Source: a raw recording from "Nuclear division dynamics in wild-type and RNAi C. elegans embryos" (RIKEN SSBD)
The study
A collection of 3D time-lapse recordings of early C. elegans embryos, either wild type or with one gene silenced by RNAi, made to measure nuclear division dynamics.

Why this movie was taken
It is one of two dcn-1 (H38K22.2) RNAi recordings listed, alongside four wild-type (N2) ones. It was not chosen for what it shows and may be uneventful. Imaging is label-free DIC: there is no fluorescent marker, and contrast comes from differences in optical path within the embryo. The six panels are six focal planes of the same embryo, 3.5 µm apart, in reading order, so a nucleus can pass from one panel to the next; this is not a projection. Stated scale 0.158 µm per pixel; the record does not say whether this is before or after shrinking. There are 180 frames, 40 s apart, from 0 to 119.3 min of recording; time since fertilisation is not recorded. Anterior is not marked. No treatment during filming is described. Each frame was shrunk and divided by its median brightness, so overall brightness changes are not meaningful. 22 frames are missing and appear black.

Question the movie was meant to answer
When and where do nuclei divide in an early embryo after dcn-1 RNAi, and does this differ from wild type?

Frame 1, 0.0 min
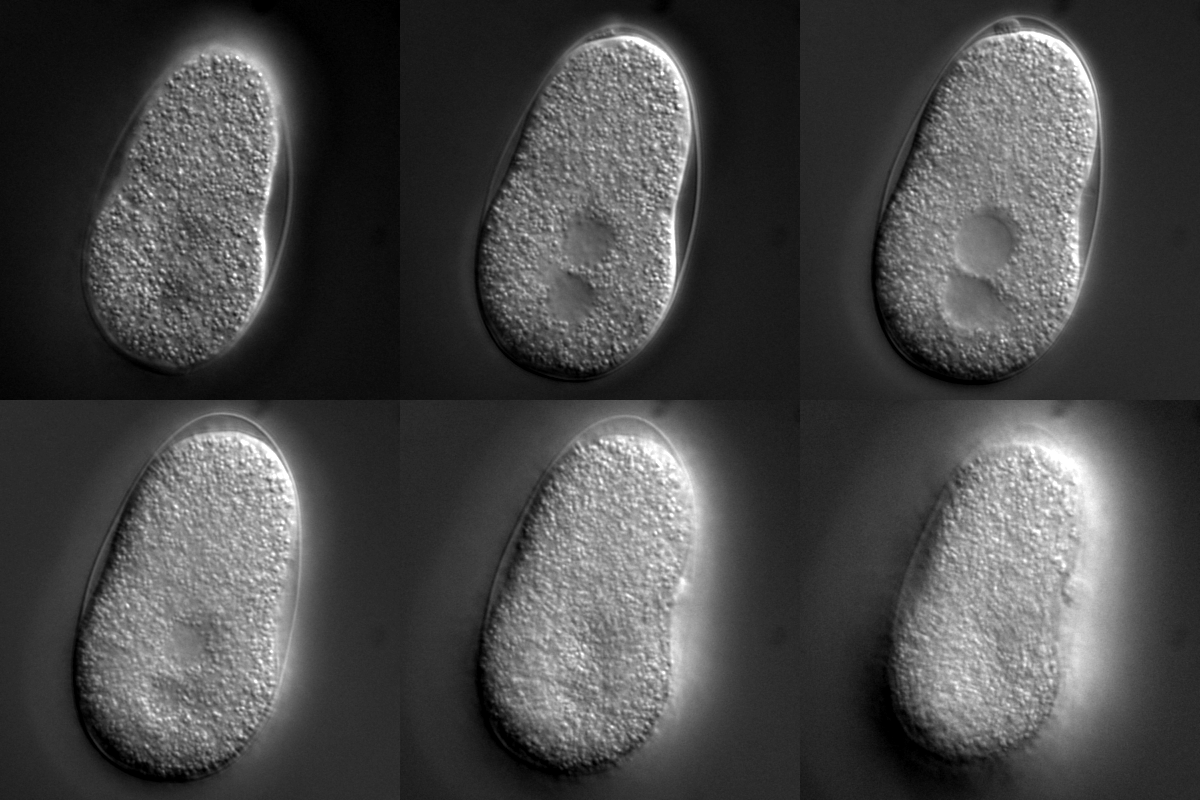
This is a one-cell C. elegans embryo in its eggshell, caught as the egg and sperm pronuclei come together before first mitosis. In DIC, both pronuclei stand out as smooth discs because they exclude the yolk granules that roughen the cytoplasm. They lie nearly touching, off-centre toward the broader end, and are clearest in the second and third planes. The cortex is indented near mid-length, which fits the transient pseudocleavage furrow of normal zygotes.

In wild type, the egg pronucleus migrates along sperm-derived microtubules to meet the sperm pronucleus in the posterior half. The broader end is therefore probably posterior, and the small body under the shell at the narrow end, likely a polar body, supports this. The pronucleus nearer the broad end would then be paternal. Normally the pair and its centrosomes next centre and rotate, and the spindle shifts posteriorly to divide the zygote into a larger AB and a smaller P1.

DCN-1 promotes attachment of Nedd8 to cullins. In other work, a CUL-3 ligase with MEL-26, backed by a parallel CUL-2 pathway, removes the meiotic katanin MEI-1 before mitosis; if katanin persists, spindles become short and misoriented (PMC5068946). So far, near-complete pronuclear meeting shows no obvious failure, and the coming spindle is the informative test.

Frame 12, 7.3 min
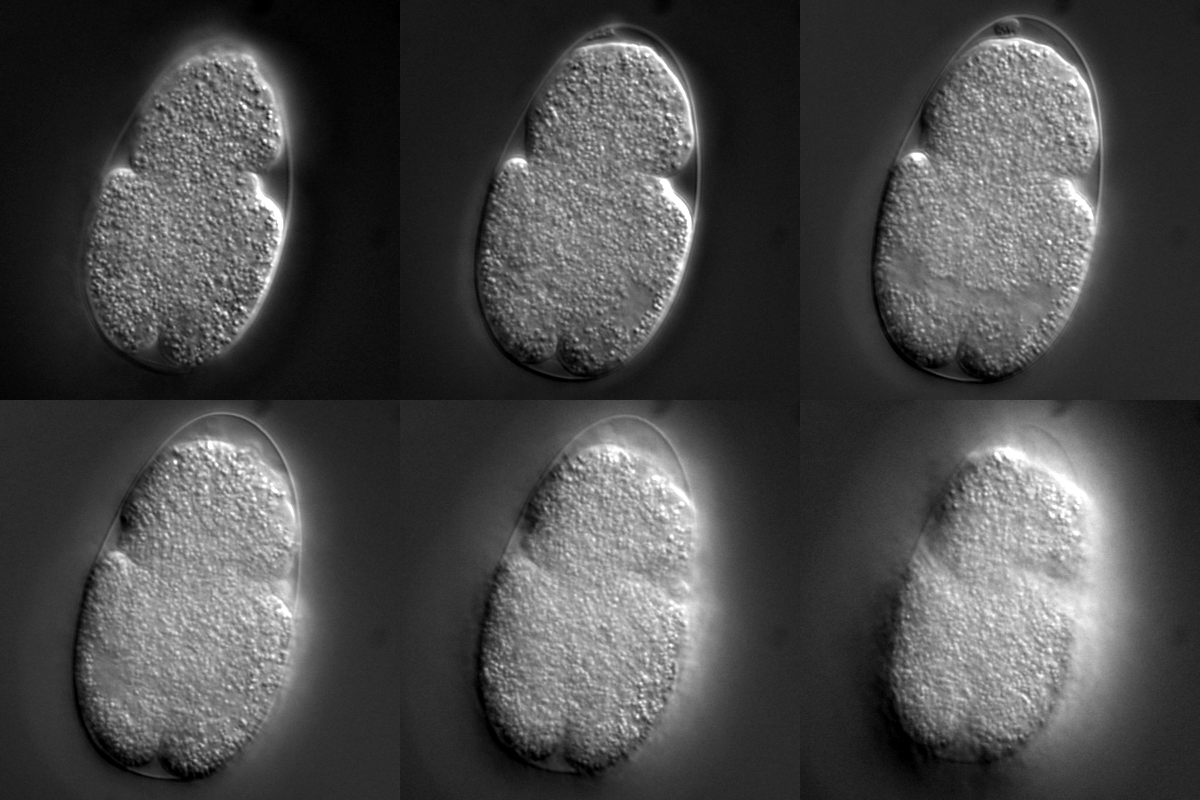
The zygote has entered mitosis without centring its pronuclei, and is now furrowing in two places, a clear departure from normal first cleavage. The pseudocleavage furrow had relaxed by 2.7 min, when the pronuclei were pressed together. Their outlines dissolved around 4 min, consistent with nuclear envelope breakdown, and the granule-poor spindle region then drifted toward the presumed posterior pole instead of the middle.

At 7.3 min that region is a transverse band near the pole, so the spindle probably lies across the long axis. The notch at the pole points toward its middle and is probably the furrow induced by the spindle midzone. The deeper mid-length furrow, begun by 6 min, lies far from it. In other embryos whose spindles sit posteriorly, through persistent katanin or loss of ZYG-9, contractility is suppressed near the asters and enhanced anteriorly, and an extra furrow forms at the boundary (PMC9799973); the same is likely here.

This fits persistent katanin shortening microtubules after weak cullin neddylation, though neither is visible. Neither furrow has closed, so the fate of both chromosome sets is open.

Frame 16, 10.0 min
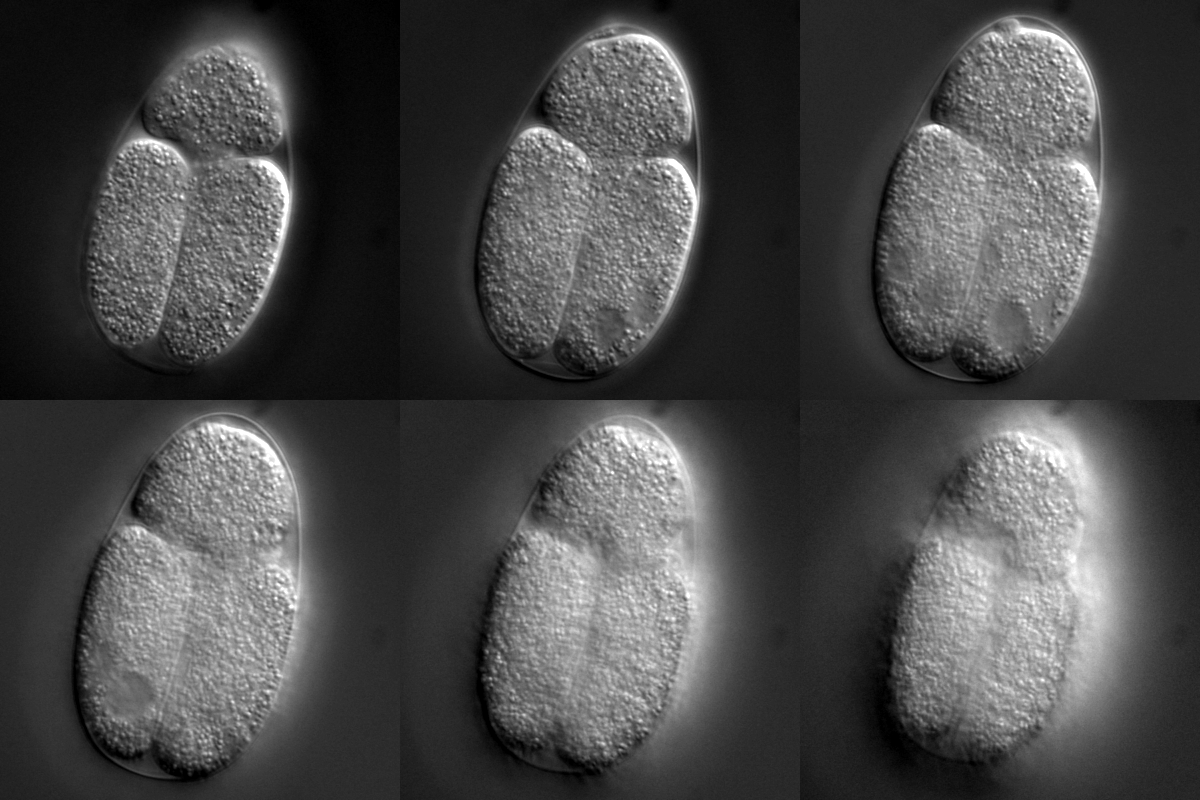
The zygote has divided lengthwise, placing one chromosome set in each of two side-by-side posterior cells. The polar notch deepened into a furrow that was about halfway through the posterior region by 8.7 min and reached the mid-length constriction by 10.0 min. A smooth nucleus has re-formed near the pole on each side, the left one slightly deeper, so the spindle lay across the embryo and tilted in depth. This strongly supports the midzone-furrow reading, and shows that the displaced spindle could still separate chromosomes into two groups, though DIC cannot show whether they are equal.

The mid-length furrow has cut the anterior lobe from the left cell, but the lobe still appears joined to the right cell by a granular neck. No nucleus is visible in the lobe, consistent with cortical constriction away from the spindle. If the neck closes, an anucleate fragment would result; if it reopens, the right cell would regain that cytoplasm. Persistent katanin remains a plausible but untested cause.

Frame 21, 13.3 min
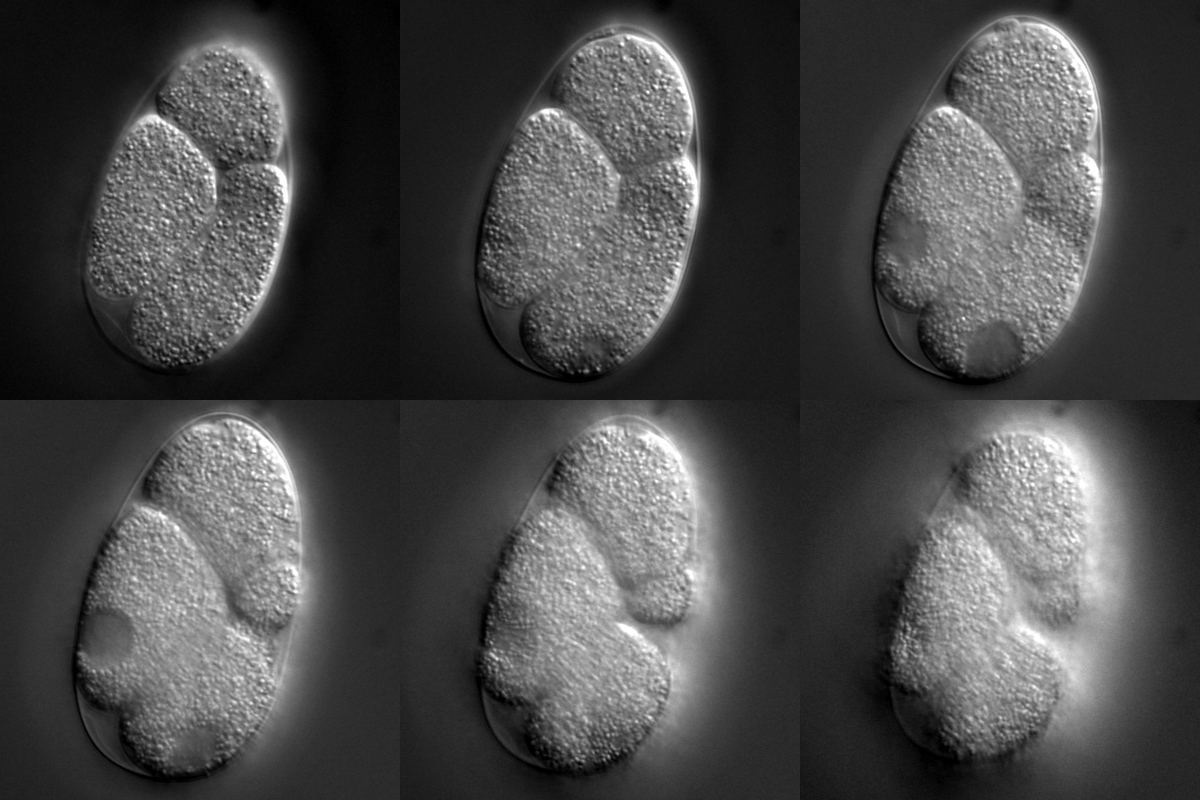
The first division now looks less secure: the two nucleated posterior cells are shifting past each other, and in deeper planes the partition between them fades from about 11 min, until their cytoplasm appears continuous at 13.3 min. The furrow may be regressing, which would leave two nuclei in shared cytoplasm, but a partition tilted by the shift would also lose DIC contrast. The polar notch and the shallow boundary persist, so my earlier "divided" was premature.

Both nuclei enlarge, as expected of interphase nuclei importing protein, so the nuclear cycle continues despite uncertain cytokinesis. The left nucleus moves away from the pole as its cell bulges anteriorly, while the right nucleus settles against the pole.

The mid-length furrow also gives way on the deep side: by 12.7 min the anterior end of the right cell has become continuous there with the anterior lobe, which still shows no nucleus. A new cleft then cuts in behind this cytoplasm by 13.3 min, after local blebbing, and leaves it as a finger hanging from the lobe. The right cell's cytoplasm is therefore being repartitioned by cortical contraction away from any spindle, probably actomyosin-driven. In shallower planes the finger still joins the right cell, so nothing is sealed yet.

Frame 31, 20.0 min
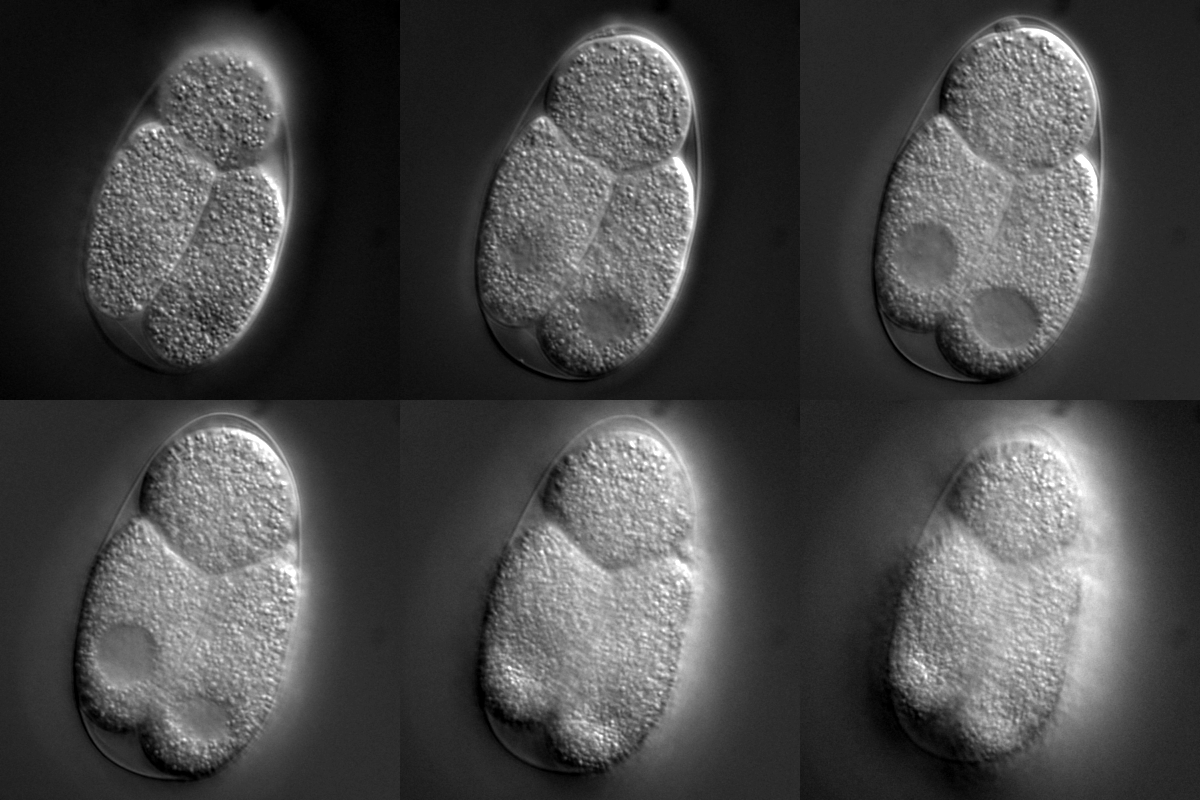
The embryo has settled into two side-by-side nucleated cells capped by an anterior, apparently anucleate lobe. The finger of cytoplasm pinches from the lobe by 16 min and rejoins the right cell, which by 18 min has filled out along that side, closing the cleft. The lobe rounds up behind a continuous boundary in every plane, consistent with sealing and cortical tension, though a thin bridge could escape DIC.

The partition between the nucleated cells is sharp again in shallower planes, weakening my suggestion of furrow regression; the earlier fading probably came partly from tilt as the cells shifted. It remains indistinct in deeper planes, so complete cytokinesis is unproven.

Both nuclei have grown into large, similarly sized discs, consistent with continued protein import. Neither has dissolved, although about 16 minutes have passed since the zygote's own envelope breakdown. In three wild-type embryos of this collection AB re-enters mitosis after about 14–15 minutes, so the nuclear cycle is already running late. Wild-type AB also divides before P1; whether these nuclei break down together will test whether that asymmetry survived the transverse division.

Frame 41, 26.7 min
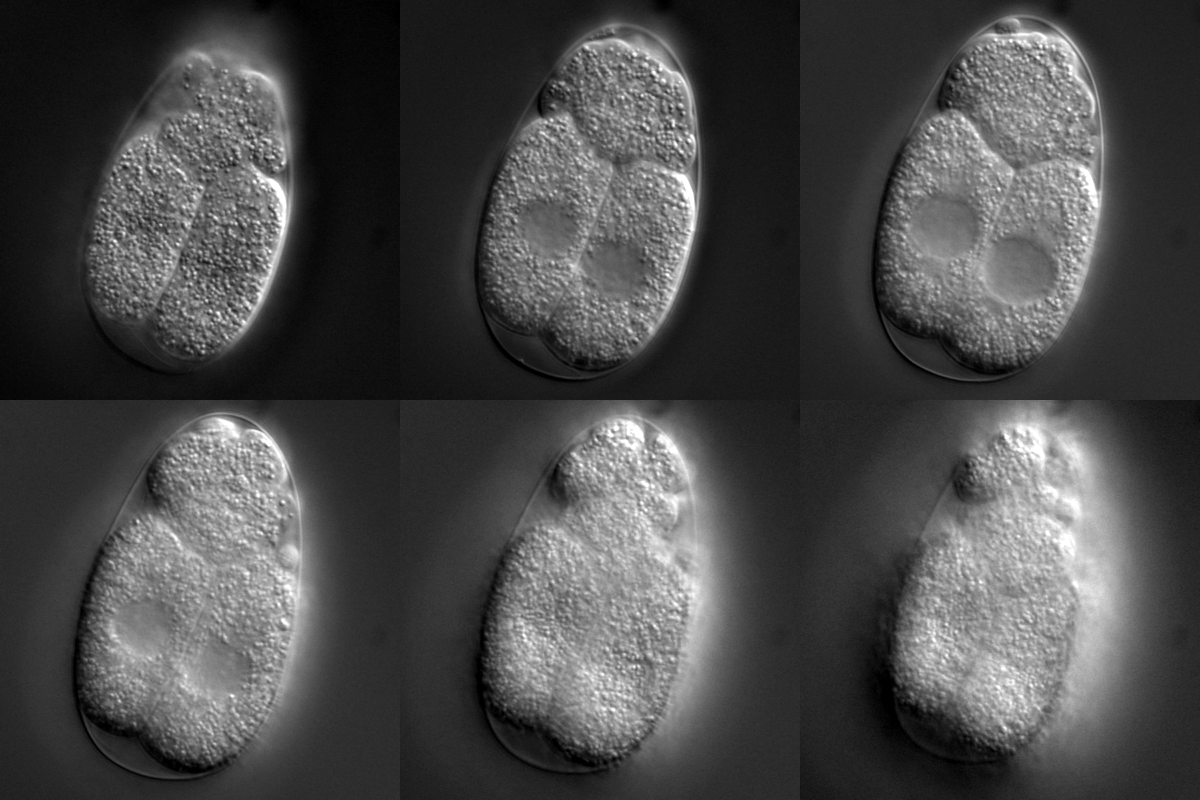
Both nuclei leave the posterior end and move anteriorly and inward toward the middle of their cells, mostly between 22 and 25 min, ending on either side of the partition. This probably reflects pre-mitotic centring, with microtubules from each centrosome pair moving the nucleus. If so, these cells have microtubules long enough to position nuclei, so any katanin excess may be partial or waning. Both nuclei remain intact discs, leaving division order open.

The lobe, smooth and round until about 23 min, begins to deform by 25 min and by 26.7 min carries several blebs and clefts around its margin. No nucleus appears in it, so its actomyosin cortex is apparently contracting without a local spindle. A cytoplasmic cell-cycle clock, seen in other anucleate egg fragments, could drive this; simple cortical instability is the alternative.

The polar notch shallows as the cells press together or the furrow partly regresses. The lobe's boundary also blurs in deeper planes, so its sealing is again uncertain.

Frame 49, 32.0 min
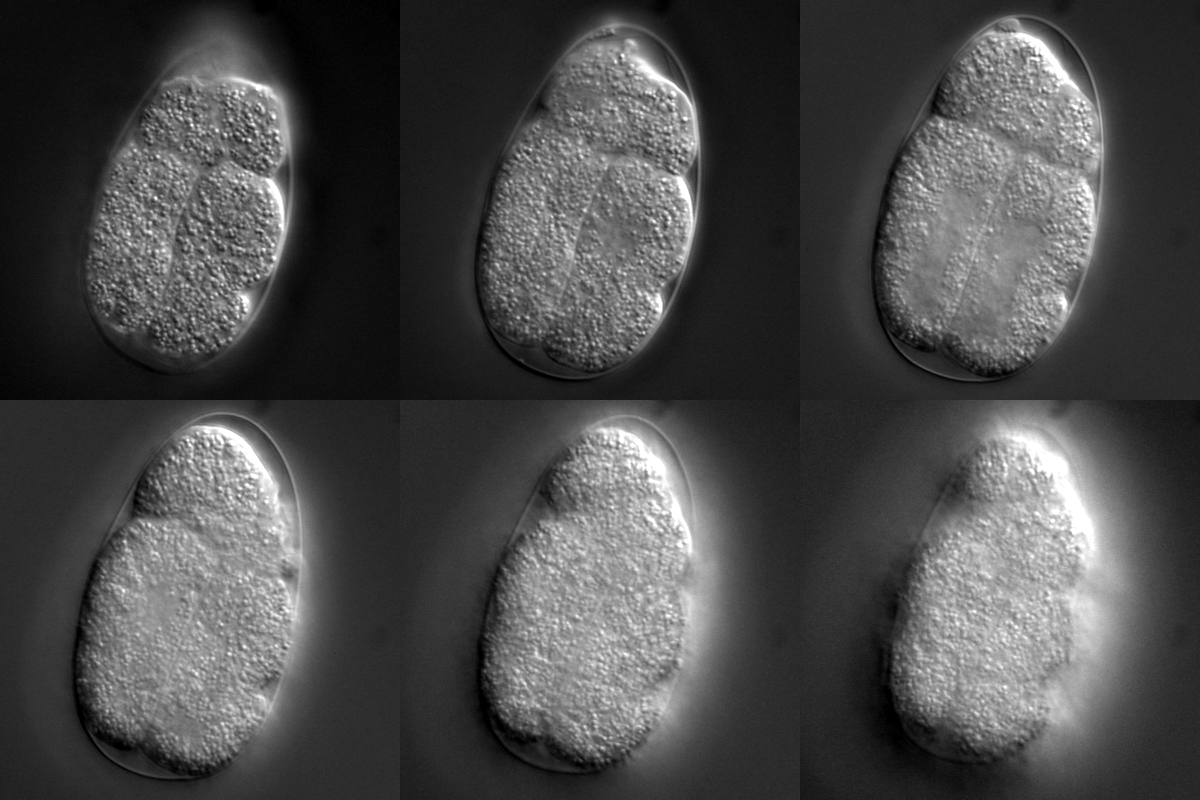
Both nucleated cells enter mitosis nearly together, and late. Their nuclei are still clear discs at 28.7 min, blur by 30.0 min and are gone by 31.3 min, consistent with nuclear envelope breakdown. That is about 26 minutes after the zygote's, against 14–15 for AB in three wild-type embryos of this collection. In other work, loss of CUL-2 with LRR-1 disturbs DNA replication and activates the ATL-1 checkpoint (PMC5068962), so weak neddylation could slow interphase; DIC cannot test this.

The right nucleus may lead slightly, but any lag is smaller than the roughly two minutes between wild-type AB and P1. Granule-poor zones then lengthen on either side of the partition, so both spindles probably lie along the embryo's long axis, perpendicular to the presumed first spindle. Wild-type AB shows this right-angle change, whereas P1 rotates its spindle. Both cells may therefore be AB-like after a transverse division that shared out polarity evenly, although cell shape alone could align them.

The lobe clefts most strongly around 28.7–29.3 min, then smooths as the nuclei dissolve, supporting a cytoplasmic clock, unless a hidden bridge links it to the right cell. A new lateral indentation in the right cell by 32.0 min may be an early furrow or just cortical contraction.

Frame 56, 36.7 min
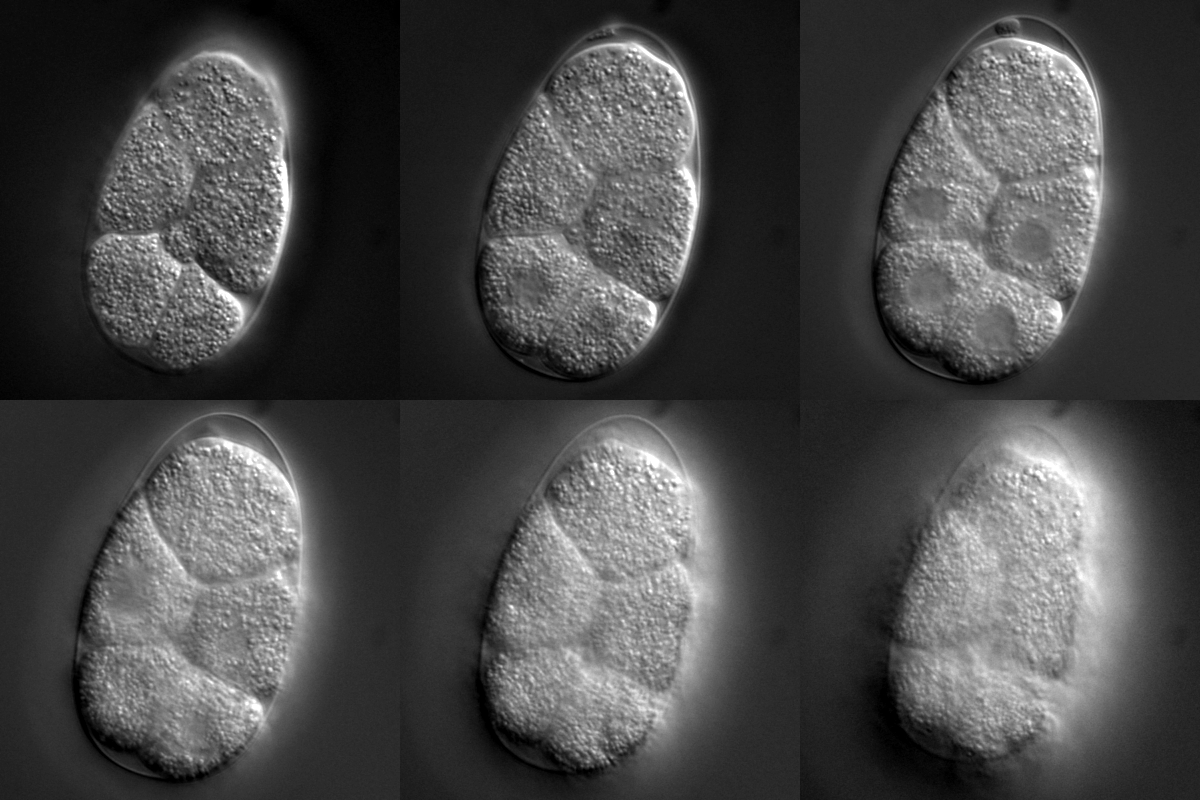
Both cells complete a second mitosis, and nuclear number doubles from two to four. The right cell's lateral indentation deepens by 32.7 min, confirming it as an early cleavage furrow, and the left cell furrows alongside it. By 34.7 min a boundary crosses both cells, with one re-formed nucleus on each side of it in each cell. This confirms two near-parallel longitudinal spindles capable of separating chromosomes and directing cleavage. The nuclei re-form within the same short window, weakening the case for normal AB–P1 asynchrony, though the right cell's larger anterior daughter leaves some P1-like asymmetry possible.

The partition between the anterior daughters now extends into deeper planes, but the posterior pair lacks a clear wall there, and their shallow boundary becomes fainter by 36.7 min. They may share cytoplasm if the first furrow was incomplete or is regressing; tilt could also hide it.

The lobe, still without a visible nucleus, relaxes into a smooth dome as mitosis ends, again compatible with a cytoplasmic clock.

